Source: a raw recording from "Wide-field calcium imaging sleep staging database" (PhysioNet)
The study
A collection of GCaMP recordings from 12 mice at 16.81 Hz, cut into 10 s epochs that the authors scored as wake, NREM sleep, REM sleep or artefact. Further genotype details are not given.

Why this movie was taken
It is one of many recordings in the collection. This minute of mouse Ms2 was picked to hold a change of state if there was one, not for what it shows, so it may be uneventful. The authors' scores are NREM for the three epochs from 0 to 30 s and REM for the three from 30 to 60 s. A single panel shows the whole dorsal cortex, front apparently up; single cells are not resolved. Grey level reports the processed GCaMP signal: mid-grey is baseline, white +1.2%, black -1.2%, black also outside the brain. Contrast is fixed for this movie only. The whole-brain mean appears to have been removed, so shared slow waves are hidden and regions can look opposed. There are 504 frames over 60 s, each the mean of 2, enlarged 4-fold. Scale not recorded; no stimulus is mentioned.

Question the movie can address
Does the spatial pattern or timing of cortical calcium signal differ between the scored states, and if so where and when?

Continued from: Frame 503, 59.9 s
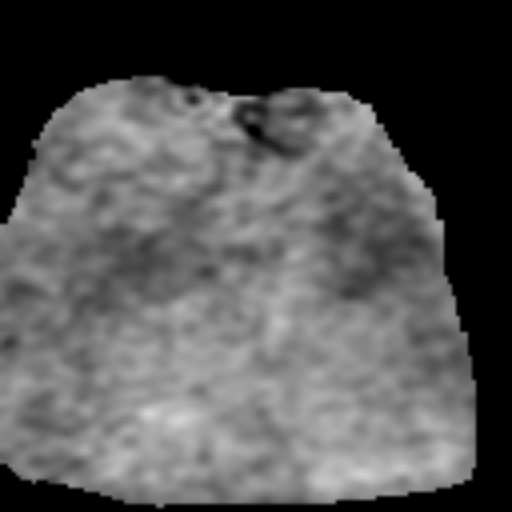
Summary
The movie follows a sleeping mouse's dorsal cortex, where GCaMP reports calcium entry into active neurons, pooled over many cells and relative to the whole-brain mean. In scored NREM (0-30 s), the cortex passed through varied regional patterns: pulsed posterior activation from 2 to 5 s, a central low of about 2 s near 6 s, bilateral sensorimotor activations at 9.6, 11.5-12.0 and 23.2-24.8 s, and front-to-back splits such as 25.5 s. The activation at 24.8 s passed backward from central to visual cortex over about 0.6 s. These fit local up and down states, in which recurrent and thalamic excitation probably builds until potassium currents and synaptic depression end it.

After 30 s the pattern narrowed gradually. Visual-parietal cortex was mostly above baseline from 39 s, while motor-central cortex sank in pulses, deeply at 47.2-48.4 and 56.0-57.9 s. Medial areas recovered before lateral ones, and by 59.9 s the contrast had waned. In other mice, motor cortex is suppressed and visual and retrosplenial cortex are more active in REM [PMC9653484]. Haemoglobin absorption may deepen the lows, since vessels dilate over tens of seconds in REM [PMC7758068].

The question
Partly. Pattern and timing differed between the scored states in this minute. NREM cortex alternated among sensorimotor, posterior and one-sided activations. A clear posterior-over-motor contrast was present about a third of the time in NREM, in spells of at most 3.6 s, but 96% of the time after 40 s, in spells of 8-11 s. Regional fluctuations at 0.5-2 Hz were roughly half as strong after 30 s, and no sensorimotor peak like that near 24 s recurred. Nothing switched at 30 s: a split begun at 28.5 s continued to 32 s, and the field was nearly level at 34 s. Faster flicker near 3 Hz was similar in both states, so is probably breathing, pulse or noise rather than slow waves. The contrast also grew by the last 10 s of REM in one other NREM-to-REM minute from this mouse and one from another mouse, but in this mouse's other minute it was already present in NREM. Mean removal and 10 s scores prevent calling it a REM signature or dating its onset.

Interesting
1. Motor-central cortex recovered medially before laterally near 48.8 and 58 s. Medial circuits may regain thalamic or recurrent drive sooner, though the medial low was also shallower. The order is moderately certain, the cause is not. Align many REM lows by recovery time, then record medial and lateral units with thalamus.

2. One hemisphere's posterior cortex was repeatedly favoured in NREM from about 14 to 26 s and again near 47 s in REM, and its central cortex was the stronger partner near 24 s, though both sides rose together. The same visual area also fluctuated about twice as much as its partner in two other recordings of this mouse. That favours uneven expression, optics or lasting anatomy over local sleep need. Confidence is moderate. Map baseline fluorescence, and test whether one-sided whisker stimulation changes the bias.

3. The sharp frontal-midline low followed sensorimotor activity in NREM with opposite sign and a delay of about 0.7 s. That delay suits venous blood volume better than weakly labelled sinus exposing a simultaneous hidden rise, but movement is not excluded. The pairing is fairly certain, the cause is open. Compare data without mean removal, haemoglobin reflectance and GFP-only mice.

